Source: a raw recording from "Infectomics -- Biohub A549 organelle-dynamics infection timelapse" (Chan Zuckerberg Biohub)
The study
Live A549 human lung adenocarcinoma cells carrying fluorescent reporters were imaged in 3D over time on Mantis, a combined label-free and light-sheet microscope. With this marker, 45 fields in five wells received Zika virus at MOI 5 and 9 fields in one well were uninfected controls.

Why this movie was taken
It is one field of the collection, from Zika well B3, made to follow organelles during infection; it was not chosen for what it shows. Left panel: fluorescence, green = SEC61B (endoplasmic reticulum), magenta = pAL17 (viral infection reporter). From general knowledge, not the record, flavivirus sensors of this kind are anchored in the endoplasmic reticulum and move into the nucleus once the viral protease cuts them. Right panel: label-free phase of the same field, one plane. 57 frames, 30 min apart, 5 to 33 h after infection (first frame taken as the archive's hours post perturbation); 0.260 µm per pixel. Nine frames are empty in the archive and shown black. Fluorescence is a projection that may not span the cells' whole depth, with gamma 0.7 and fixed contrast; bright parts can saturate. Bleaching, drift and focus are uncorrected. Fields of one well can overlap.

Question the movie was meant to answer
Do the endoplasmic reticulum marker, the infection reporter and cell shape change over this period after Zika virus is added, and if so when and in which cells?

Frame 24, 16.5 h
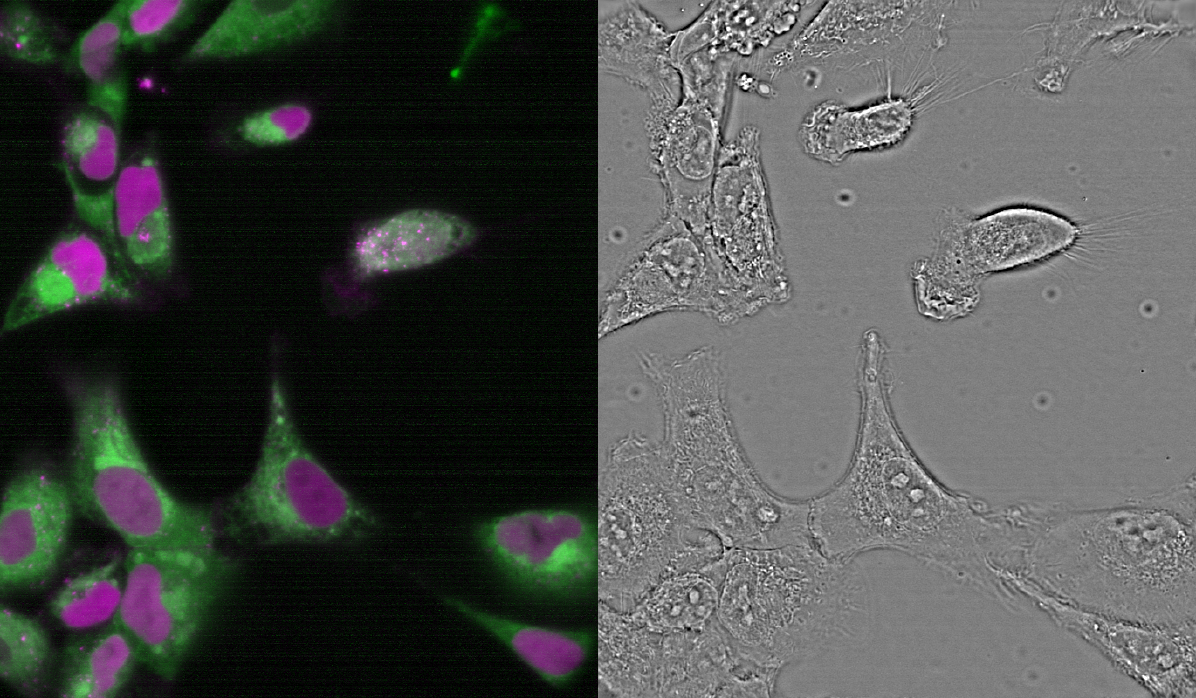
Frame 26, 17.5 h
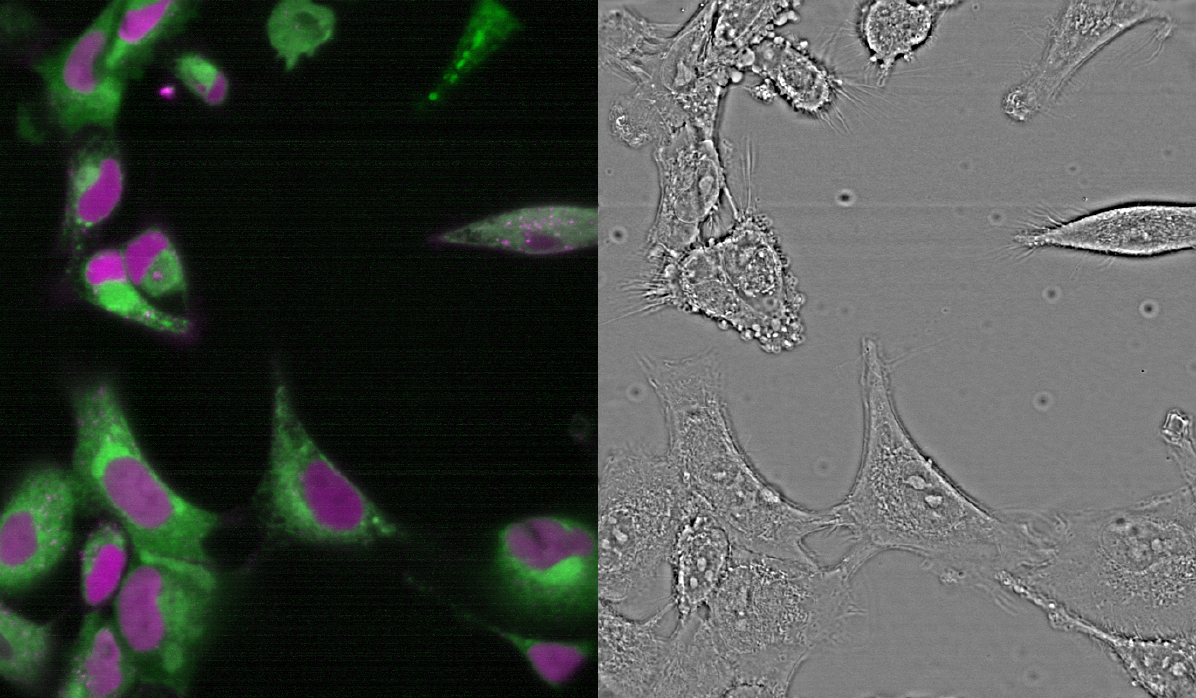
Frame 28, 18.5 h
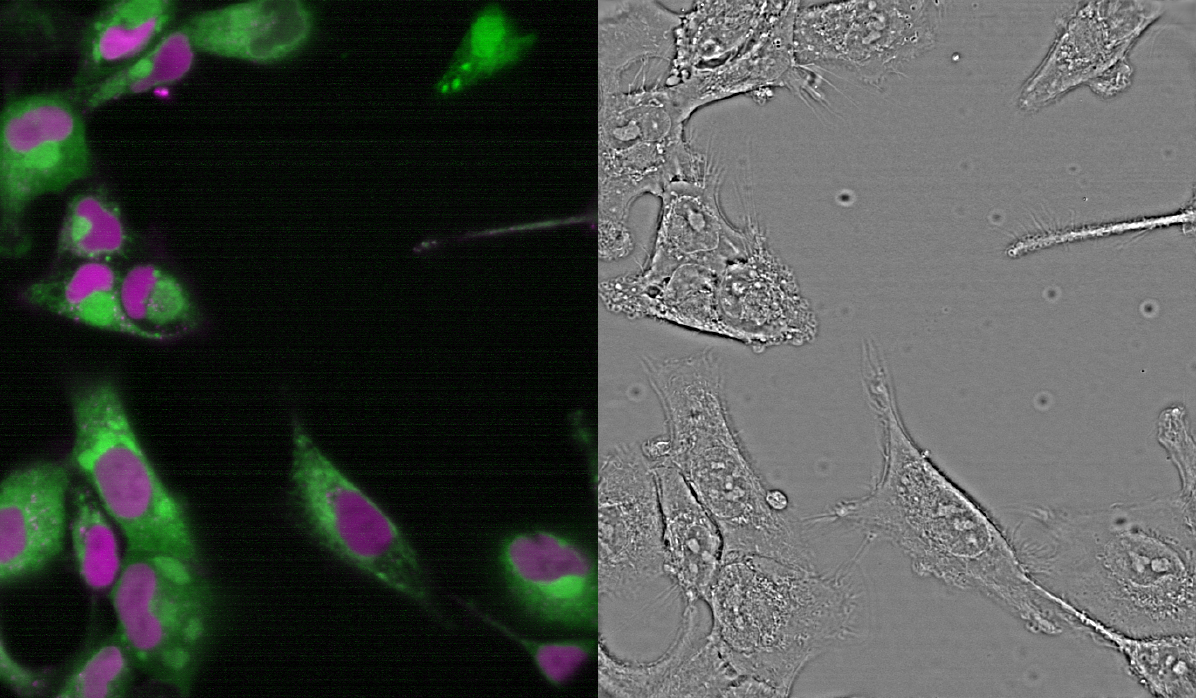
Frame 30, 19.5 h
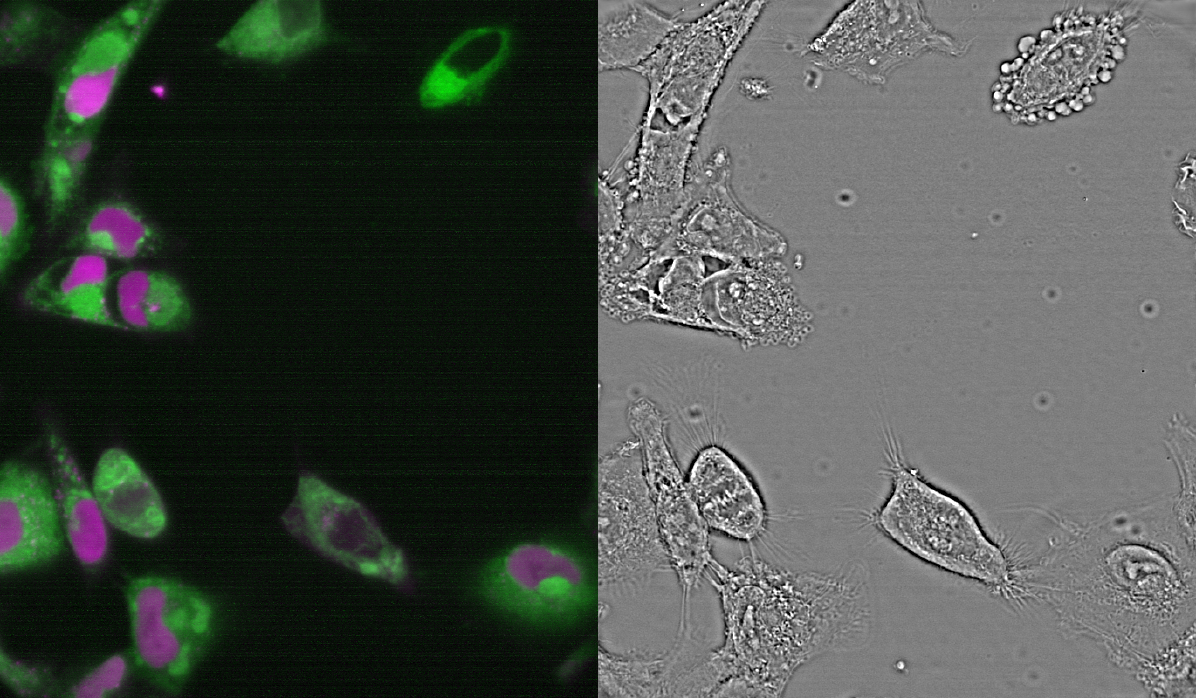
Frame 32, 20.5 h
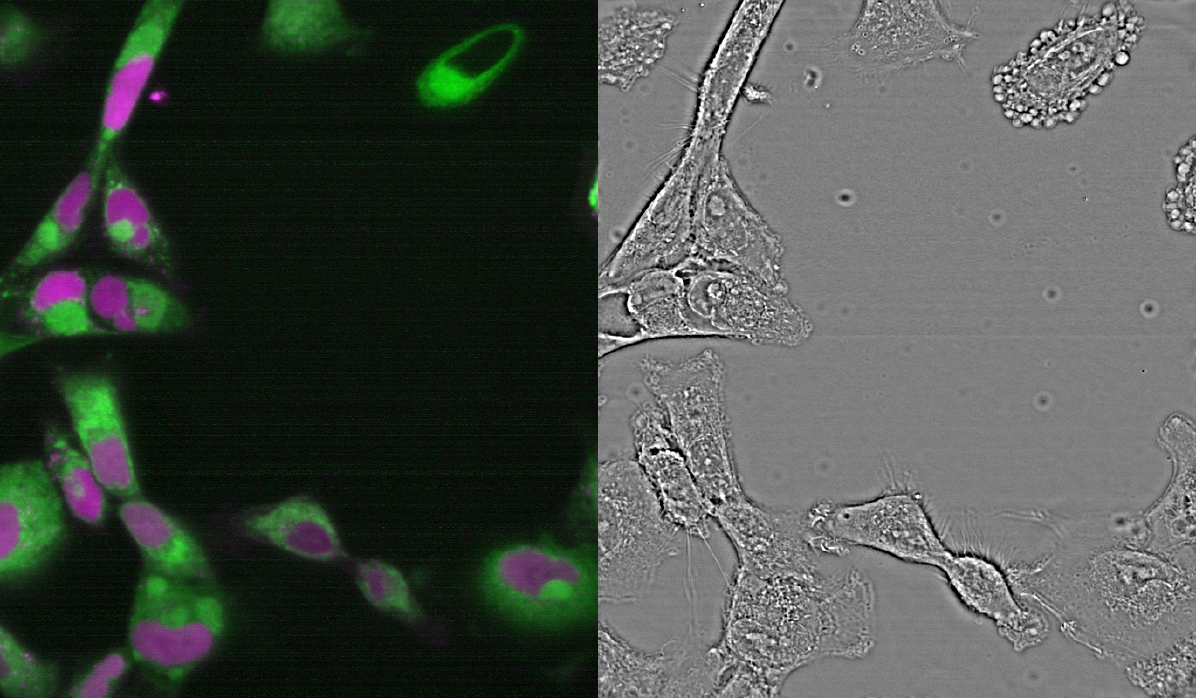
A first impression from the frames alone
An ER condensation already present before mitosis appears to disperse during division and re-form in both daughters. Seen: at 16.5-18.5 h the mother has bright SEC61B patches around its nucleus. At 19.0-19.5 h, when nuclear pAL17 is lost and the cell rounds, SEC61B is more even apart from the excluded central zone. By 20.5-22.5 h both daughters have dense juxtanuclear patches. Established: the ER is reorganised and cleared from chromosomes in mitosis, and the centrosomal microtubule array that could gather membranes is rebuilt afterwards. Inference: the daughters may be rebuilding an inherited state rather than starting condensation afresh, which changes the reading in the notes. If so, the structure depends on interphase microtubules and both daughters inherit what is needed to make it.

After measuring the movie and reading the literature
Infected cells' dense ER partly survives division
In 2 of 2 Zika-exposed cells whose dense clumps of endoplasmic reticulum could be followed through division, the clumps loosened but were still uneven while the cell was rounded, and both daughters had dense patches beside the nucleus about half an hour to an hour later; 9 rounded uninfected cells looked nearly even.

Two things the claim needs could not be tested: whether the dense ER is viral (no viral stain), and whether daughters inherit it or rebuild it (no membrane label, 30-minute frames).

The sequence itself is real. Before division the cell carries bright SEC61B patches against its nucleus, one at each end by 18.5 h. At 19.0 h the nuclear reporter spills out, at 19.5 h a metaphase plate is visible, at 20.0 h there are two cells, and by 20.5-21.0 h each has a dense patch beside its refilled nucleus.

'Disperses' is half right. The share of SEC61B in bright patches was 0.37 before division, 0.39 at metaphase and 0.39 in the upper new daughter, but 0.14 in the lower. Across twelve mask and cutoff choices the medians are 0.33, 0.29, 0.30 and 0.06. So one daughter kept a mass while its sister briefly looked like an uninfected daughter. The released reporter, filling the cell, barely follows the patches, which speaks against thickness alone.

A second cell, in well A4, behaves alike: dense before, uneven while rounded, dense in both daughters within about an hour. That makes 2 of 2 condensed mothers in two of three Zika movies. At the rounded stage their coarse unevenness is 1.61 and 1.70, against 1.17-1.34 in nine uninfected cells from one well; a tenth, 1.51, may include a neighbour.

Four results go the other way. In the first frame after division only 1 of 3 measured daughters is clearly above control daughters. Two Zika cells with no obvious large mass were also uneven when rounded (1.47, 1.81). Uninfected daughters of one cell gathered ER beside the nucleus within 30-60 minutes to similar overall contrast. And summed SEC61B nearly halves when the cell rounds, so the projection probably misses part of it, as it does in controls.

The best reading, at about 45%, is that dense ER loosens, partly survives and re-compacts. The first reader's dissolve-and-rebuild version remains possible at about 25%. Its link to interphase microtubules is untested here, and published Zika ER compartments assemble and grow without microtubules, though misshapen.

The record has no paper. The nearest work, PMC8699624, describes the Zika viroplasm and apparently normal mitoses, but the passages I read do not follow the viroplasm through one. I found no report that does, within a limited search. With two cells, this is a lead worth counting, not a result.

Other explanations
1. Near-complete loosening, then fast re-formation in each daughter (first reader), about 25%. For: 2 of 3 daughters are even or nearly so in the first frame after division. Against: patches remain at f29-30 and in the upper daughter. Its claim of dependence on interphase microtubules is untested here; published Zika ER compartments assemble, grow and merge under nocodazole, though microtubules organise them.
2. Ordinary mitotic ER handling, about 20%. For: uninfected daughters of control B have one-sided juxtanuclear ER, p95/median 2.17 and 2.38 at f14 and 2.07-2.32 at f16-17, with 2.02 before and 1.46 at metaphase, which meets part of the first reader's own refutation test. Tubular ER proteins gather at spindle poles in normal mitosis. Against: controls look even when rounded and by eye lack sharp compact masses; general ER markers show no polar preference.
3. Infection-wide unevenness, cell shape or projection loss, about 10%. For: the two cells without a large mass, and the halved SEC61B sum at rounding. Against: controls lose signal too yet stay even; pAL17 does not follow the patches.

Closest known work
Nearest: PMC8699624 (passages opened). Zika condenses ER into a viroplasm; it assembles with nocodazole but loses its toroidal shape and gains extra fragments; the few mitotic infected cells have apparently normal spindles and cytokinesis (its Figure S1a, not viewable here, might show such a cell). What is left as new: following the dense ER through division.
PMC10754076 (passages opened): ER clusters converge into perinuclear main replication compartments from about 16 hpi; nocodazole does not change growth or speed. No hit for mitosis, mitotic, cell division or daughter.
PMC13337110 (passages opened): mitotic redistribution and equal inheritance of ER; no infection found in the passages read.
PMC9640912 (passages opened): DENV protease reporter with ER marker, live single cells; no division result found.
PMC4554919, PMC7708840: abstracts only.

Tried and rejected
Thickness as the full explanation (disfavoured). Saturation, blank frames, display gamma (rejected). Complete dispersal in all parts (rejected for the mother and upper daughter; not rejected for the lower daughter). Juxtanuclear gathering after division as infection-specific (rejected). Projection loss as sole cause (not excluded, made less likely by controls). Candidate cells in field_B_4_fov3 (none scorable). Control F set aside and reported. Searches on organelle or replication-compartment inheritance in mitosis found no direct report. The first draft miscounted the controls; the count is now 10 measurements of 9 cells.

